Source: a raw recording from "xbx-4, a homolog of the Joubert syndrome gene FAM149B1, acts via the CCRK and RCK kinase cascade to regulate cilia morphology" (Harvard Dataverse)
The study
The authors study XBX-4, the worm homolog of the Joubert syndrome protein FAM149B1, in sensory cilia. They film GFP-tagged XBX-4 in amphid, phasmid and AWA cilia of living wild-type worms and dyf-18 mutants (DYF-18 is the worm CCRK kinase).

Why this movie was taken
It is one of many recordings collected for kymographs and particle velocity measurements. The deposit also includes recordings filed as not moving or discarded, so movement should not be assumed here. This one shows the head of a wild-type worm, imaged at the amphid cilia. Grey is XBX-4::GFP, expressed from the xbx-4 promoter (promoter and tag order inferred from the file name). Dendrites and tissue autofluorescence may also be in the field. Single plane, one channel, 512 x 512 px at 0.133 µm per pixel (about 68 µm across); 210 frames about 0.3 s apart, 0 to 62.9 s. No stimulus is recorded; age, immobilisation and body orientation are unknown. Frames are lightly smoothed, gamma 0.5, not bleach-corrected; bright spots may clip. The stack was probably motion-aligned, so shifting black edges and whole-image jumps or rotations may be artefacts.

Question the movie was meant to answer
Does XBX-4::GFP move along amphid cilia in wild-type worms, and if so, in which direction and how fast?

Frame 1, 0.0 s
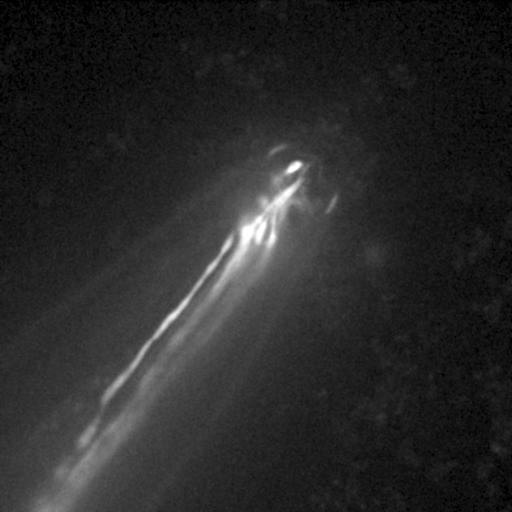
The amphid is the worm's main chemosensory organ in the head. Each of the paired amphids has 12 neurons whose dendrites run to the nose, most ending in cilia bundled in a channel open to the outside. Here one dendrite lies in focus, with others blurred beside it. They lead to several bright swellings, probably ciliary bases with their periciliary membrane, from which thin cilia converge toward the nose as a bundle roughly 9–10 µm long, bases included.

Cilia make no protein, so their components must enter from the dendrite through the transition zone. In other work on these channel cilia, kinesin-II and OSM-3 carry IFT trains outward at about 0.7 µm/s along the doublet middle segment, OSM-3 alone runs faster on the distal singlets, and dynein returns them at roughly 1 µm/s. The recording asks whether XBX-4 rides such trains, diffuses or stays anchored.

At the start, XBX-4::GFP is present in dendrites and cilia and strongest at the bases, which may mean a docked pool, though overlapping cilia and thicker compartments also add signal. The bright spot near the nose could be ciliary tips or another neuron's ending, and the short flanking arcs may be other sensory endings or cuticle autofluorescence. A single frame cannot show whether any of this XBX-4 is moving.

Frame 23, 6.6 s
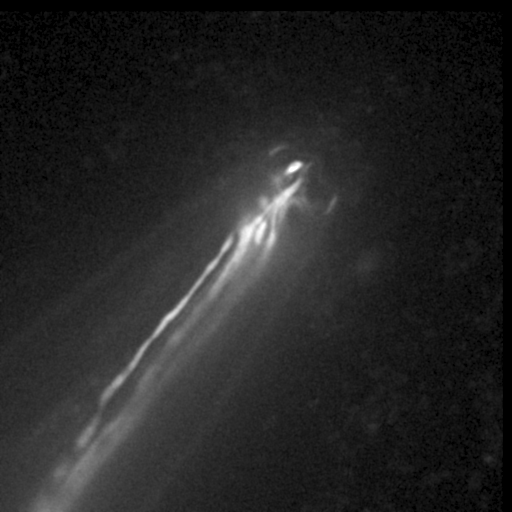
XBX-4::GFP keeps the same distribution over these 6.6 s: strongest at the ciliary bases and the spot near the nose, weaker along the converging cilia and the in-focus dendrite, whose main swellings stay put. That argues for a standing pool, but individual molecules could still exchange within it. No particle can be followed along a cilium. This does not rule out IFT: at 0.7 µm/s a train would cover about half the bundle in this time, and faint trains in overlapping cilia would easily be hidden.

The bases, dendrites and surrounding haze all dim modestly. Photobleaching is the likeliest cause, perhaps with slight defocus, rather than XBX-4 leaving the bases, since no other compartment brightens in exchange.

The worm probably slid about 2 µm noseward, because faint spots outside it shift backward together with the alignment borders. Those spots therefore seem not to belong to the head, and velocities must be measured relative to the cilia.

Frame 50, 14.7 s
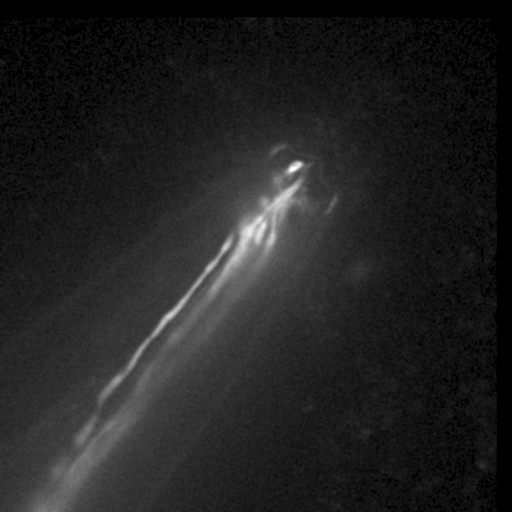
XBX-4::GFP holds the same pattern for another 8 s, which strengthens the case for a standing pool at the ciliary bases and in the spot near the nose. No base empties, no cilium fills, and no particle can be followed securely along the bundle. A steady picture could still hide a balanced flow, with anterograde and retrograde IFT cancelling out. Over 8 s a 0.7 µm/s train would cover almost 6 µm, so frames this far apart cannot separate trains from anchored protein; that takes tracking along a single cilium at the full frame rate.

The swellings along the in-focus dendrite also hold their places to within about 0.2 µm, so they are probably local thickenings or stationary deposits rather than vesicles being hauled toward the cilia.

Dimming continues in both dendrites and cilia, with the bases now at about 70% of their starting brightness, still best explained by bleaching. The worm probably creeps about another 1 µm noseward: the spots outside it keep shifting backward at about 0.3 µm/s until roughly 10 s and then almost stop.

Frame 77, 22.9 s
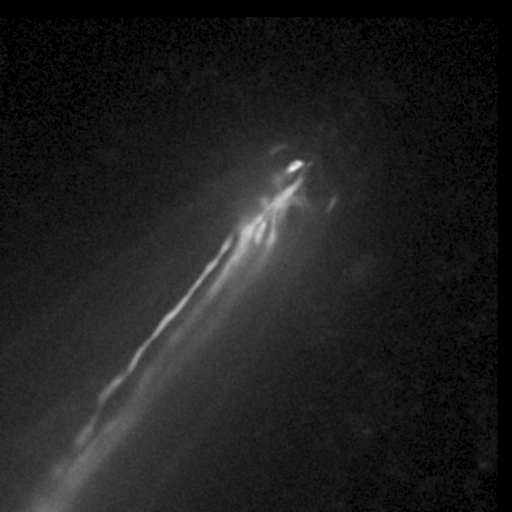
XBX-4::GFP again keeps its overall distribution, yet at the full frame rate faint brighter stretches now seem to travel along single cilia toward the nose. One leaves near a base at about 14.4 s at roughly 0.7 µm/s, and others follow near 17 and 21 s at about 1.0–1.2 µm/s. These are speeds expected of kinesin-driven IFT, about 0.8 µm/s on middle segments and 1.2–1.3 on distal ones (PMC3112216). Each is only a few percent of the local signal, close to the noise, so none is secure alone. No return track stands out.

No large one-way shipment occurs: 23 s is longer than an IFT round trip of about 15–20 s, and the bases and converging cilia keep their pattern. If those streaks are trains, they carry a small share of XBX-4 past a much larger retained or steadily exchanging pool.

The bases have faded to just over half their starting brightness, and the spot near the nose dims too once it stops clipping, so this is no evidence of XBX-4 accumulating at tips. Bleaching remains the likeliest cause.

The worm has almost stopped creeping, so sliding is less likely to mimic transport. About 23 µm behind the ciliary bases, the thin dendrite has bent into a sharper kink, about 0.55 µm deep against 0.25 µm at the start, perhaps as surrounding tissue shifts.

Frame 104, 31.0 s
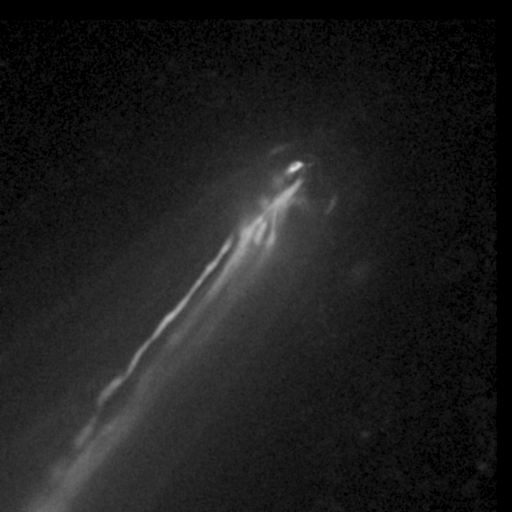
XBX-4::GFP shows no net redistribution over another 8 s, while a few more faint stretches seem to move noseward along the cilia between about 23 and 27 s, at roughly 0.6–1.1 µm/s. They are again only a few percent of the local signal, so they suggest sparse anterograde trains rather than prove them, and a return flow cannot be separated from noise. The same ciliary bases stay strongest and the cilia converging from them keep their relative brightness. After 31 s, most XBX-4 therefore appears to sit in a large stable or slowly exchanging pool.

The dendrites, bases and flanking arcs fade further together; the bases are now below half their starting brightness and the in-focus dendrite near 60%. Bleaching explains most of this, perhaps with slow defocus of the bases. It says little about supply from the cell bodies, which may also be bleaching and lie too far behind for dendritic delivery to arrive within this recording. The arcs' fading does not identify them, because autofluorescence can bleach too.

The outside spots shift only about 0.3 µm backward relative to the head. The rear swellings of the thin dendrite have slid about 0.5 µm away from the ciliary bases since the start while its front barely moved, at about 0.02 µm/s. That is far too slow for motor transport and suggests slight stretching or tilting of the head tissue.

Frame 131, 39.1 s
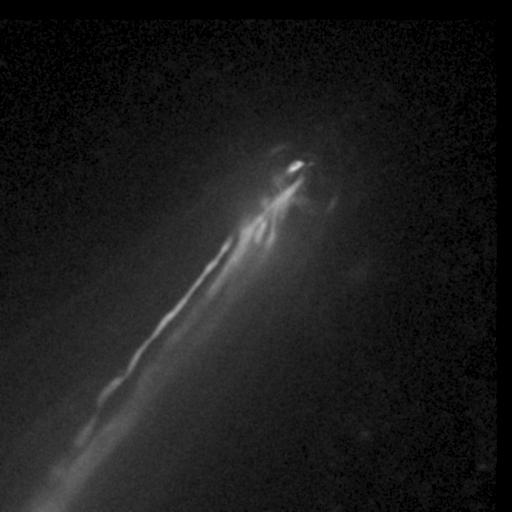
XBX-4::GFP keeps its standing pattern for another 8 s. It remains strongest at the ciliary bases and in the spot near the nose, with continuous signal along the converging cilia. One or two faint noseward streaks at about 1.1–1.3 µm/s appear near 35–36 s, within the range of OSM-3-driven IFT, but they barely rise above the noise and no return from a tip is clear. The worm has now practically stopped: the spots outside it move about 0.1 µm relative to the head. Sliding therefore cannot produce or hide such streaks here.

A train carrying about 5% of the local signal should have stood out, whereas one carrying 3% would not. Any XBX-4 traffic is therefore faint against the pool.

Bases and dendrites fade by a further tenth or so, again without one gaining as another loses. Such shared bleaching cannot distinguish anchored XBX-4 from exchanging XBX-4; bleaching a single cilium and watching its recovery could. The dendritic swellings and the kink behind them hold where they were 8 s earlier.

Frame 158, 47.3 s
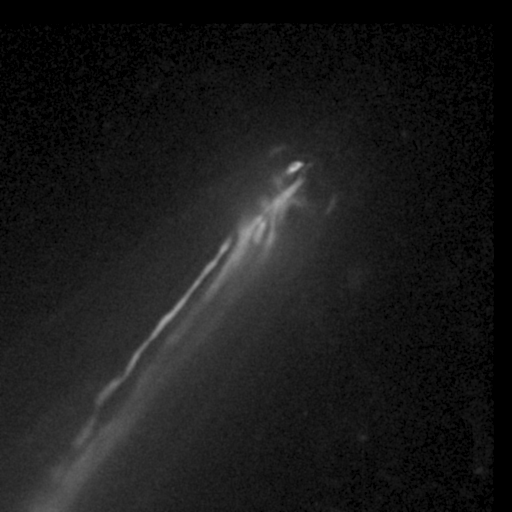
XBX-4::GFP still shows no net movement between compartments, now over two to three times the expected IFT round trip. The ciliary bases and converging cilia keep their pattern, and the few faint noseward streaks, near 40–43 s at roughly 0.5–1.1 µm/s, are again close to the noise. This fits a mostly retained pool with weak kinesin-driven traffic past it, though balanced exchange remains possible.

The bright spot near the nose stays separate from the bundle's bright end, about 2 µm away and off to one side, with only weak haze between them. A very faint thin line does continue past the bundle's end, running alongside the spot for about 2 µm. It may be thin distal segments, which would put these cilia's tips there rather than in the spot. The spot is then more likely another sensory ending, and its steadiness says little about tip retention in this bundle.

The dendrites and bases fade more, the bases to about a third of their starting brightness and the in-focus dendrite to about half. Bleaching explains most of this; the larger loss at the bases suggests that they have also drifted slightly out of focus.

The worm's earlier stop was only a pause: outside spots shift backward roughly 0.7 µm, so slow noseward creep has resumed, far slower than IFT. As it does, the rear dendritic swellings slide a further 0.1–0.2 µm back from the cilia, so the whole dendrite appears gently stretched or tilted.

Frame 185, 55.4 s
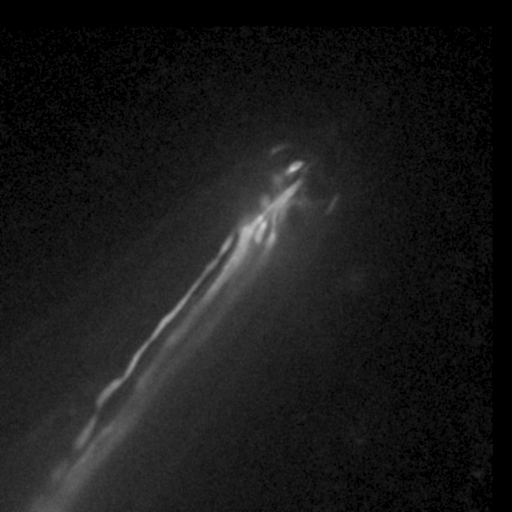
The amphid neurons now lie at a slightly different depth in the focal plane, probably because the head rolled or shifted, or the stage drifted. XBX-4::GFP has not surged into them. Between about 53 and 54.5 s the ciliary bases regain over a third of their brightness, the neighbouring dendrites sharpen along some 20 µm and a flanking arc becomes crisper, while one or two of the spots outside the worm weaken slightly. Cargo moving at around 1 µm/s could not fill that length in 1.5 s, and an unrelated ending would not sharpen with it. The whole length changes at once, unlike the slanted track of a train.

The new plane shows more clearly that XBX-4 occupies several dendrites, one of which can now be followed to the brightest base, and that separate bases feed cilia into the bundle. The sudden recovery of the bases also shows that part of their earlier fading was loss of focus rather than loss of XBX-4. Their brightness before and after this step should not be compared as protein amount.

No particle can be followed through this change, and bases and dendritic swellings stay put. The worm creeps only about another half micrometre noseward.

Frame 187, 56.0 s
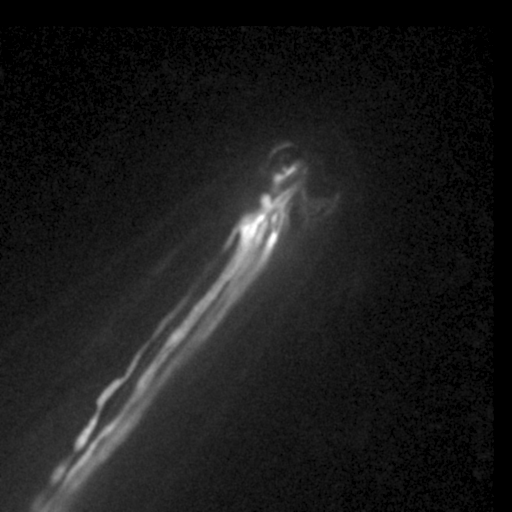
The head shifts again relative to the focal plane, this time more abruptly, bringing a deeper or shallower layer of amphid neurons into view. Within two frames, mostly the last 0.3 s, neighbouring dendrites sharpen along some 40 µm and the bases brighten by about 80%, while the front half of the previously sharp dendrite fades and its rear swellings double in brightness. Motor transport near 1 µm/s could not refill dendrites that fast. Simultaneous gains and losses fit a head roll or twitch, or a stage or focus shift, rather than XBX-4 transfer between neurons. Two of the clearest spots outside the worm lose about half or more of their contrast, so the focal plane itself may have moved.

In this plane, XBX-4::GFP is clearly present in at least two further dendrites or dendrite bundles, one leading to the outer base, which more than doubles in brightness. The cluster of bases therefore belongs to several neurons at different depths. The bases keep their positions, so many are probably the ones seen before, now nearer focus. Near the nose, the single spot dims and resolves into a short rod, and the blurred patch behind it sharpens into a second spot. Together they resemble another cilium with its own base. The arcs extend into fuller curves beside the lips, as cuticle could; their identities remain open.

Kymographs should not be read across this jump, because it changes which parts of the cilia are sampled.

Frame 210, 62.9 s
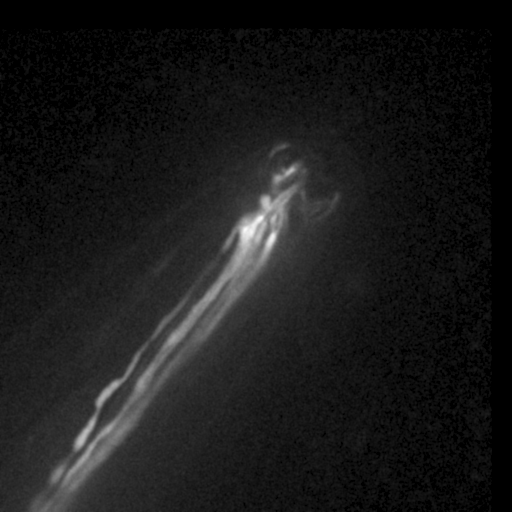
The newly focused amphid neurons show the same standing pattern of XBX-4::GFP as the earlier layer. The bright bases hold their relative strength, and the uneven bright stretches along the thicker dendrites stay put, as do the swellings of the thin dendrite. At about 1 µm/s, a dendritic carrier would have advanced roughly 7 µm, so these stretches are probably thickenings, overlaps or stationary deposits. Small, fast carriers could still pass unseen.

The head stays near its new focal level after the abrupt shift. The cilia near the nose lose almost no brightness while the bases and dendrites dim by about a tenth; a small tilt or focus change explains this better than protein moving from base to tip. The flanking arcs hardly fade. Overall dimming again fits bleaching.

Over the whole minute, XBX-4 is present in dendrites and cilia with a persistent pool at the bases. Before the focus changes, faint streaks ran noseward along the cilia at roughly 0.7–1.1 µm/s, more often than along dendrites or surrounding haze. That supports weak anterograde IFT, but no single streak was secure and no return traffic stood out. The 7 s in this plane are too short to add to that.

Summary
Amphid neurons sense chemicals through cilia at their dendrite tips. Because cilia make no protein, XBX-4 must enter from the dendrite through the transition zone. In other work, kinesin-II and OSM-3 carry IFT trains outward at about 0.8, then 1.2–1.3 µm/s, and dynein returns them at about 1.1–1.3 µm/s (PMC3112216).

From 0 to about 53 s, XBX-4::GFP kept one distribution: strongest at the ciliary bases and a spot near the nose, weaker along the converging cilia and dendrites. No base emptied and no cilium filled, although this lasted more than two expected IFT round trips. That suggests a large retained or steadily exchanging pool. Faint streaks moved noseward past it. By 47 s the bases had lost about two thirds of their brightness and the in-focus dendrite about half, mostly by bleaching, with some defocus of the bases. The worm probably crept about 3 µm noseward in the first 10–15 s, then much more slowly.

Bases and neighbouring dendrites sharpened at about 53–54.5 s, then more abruptly near 56 s while the front of the original dendrite faded. This was probably a head roll or focus shift, far too fast for transport. The new plane showed the same base-enriched pattern until 62.9 s.

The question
Partly answered. XBX-4::GFP is present in wild-type amphid dendrites and cilia and concentrated at their bases (0.0, 14.7 and 39.1 s; more dendrites at 62.9 s). At full frame rate, faint streaks ran toward the nose along the cilia at roughly 0.7–1.1 µm/s, median about 0.9 (clearest from 14 to 25 s). Along three traced cilia, which share their distal part, they were two to four times as frequent as along equal lines in dendrites or haze. The direction and speed fit anterograde IFT. They carry only a few percent of the local signal, so no single one is secure and the speed is provisional. Rearward streaks were not clearly more frequent than in those controls, so retrograde movement is unresolved. Another recording that seems to show the same worm gave a similar noseward excess, and a different wild-type worm showed slanted tracks in both directions in a cilium but not in its dendrite. Single-cilium labelling and bleaching one cilium would separate sparse traffic from the pool. Kymographs should not cross the changes near 53–56 s.

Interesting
1. XBX-4::GFP fills long stretches of dendrite, with uneven bright regions that persist (0.0–55.4 s; other dendrites at 62.9 s). These could be thickenings or stationary deposits, or overexpression could fill the dendrites. I am confident they persist, but not of their cause. A membrane or cytosolic marker and an endogenously tagged XBX-4 would separate these.

2. The thin dendrite bends about 23 µm behind the bases: its kink deepens from about 0.25 to 0.6 µm between 0 and 30 s, then holds, even across the focus jump at 56 s. Its rear swellings slide about 0.7–0.8 µm away from the cilia by 55 s while its front barely moves. The tissue may be stretching or tilting as the worm creeps. I am confident of the bend, less of the cause. Volume imaging in immobilised and freely moving worms would test it.

3. Near the nose, the spot resolves after 56 s into a short rod with a second spot at its rear, like another cilium with its own base, perhaps of the opposite amphid or another sensillum. The arcs fill out into curves beside the lips, where cuticle autofluorescence is plausible. I am moderately sure that several structures lie there, but unsure what they are. Cell-specific markers and non-transgenic controls for autofluorescence could identify them.

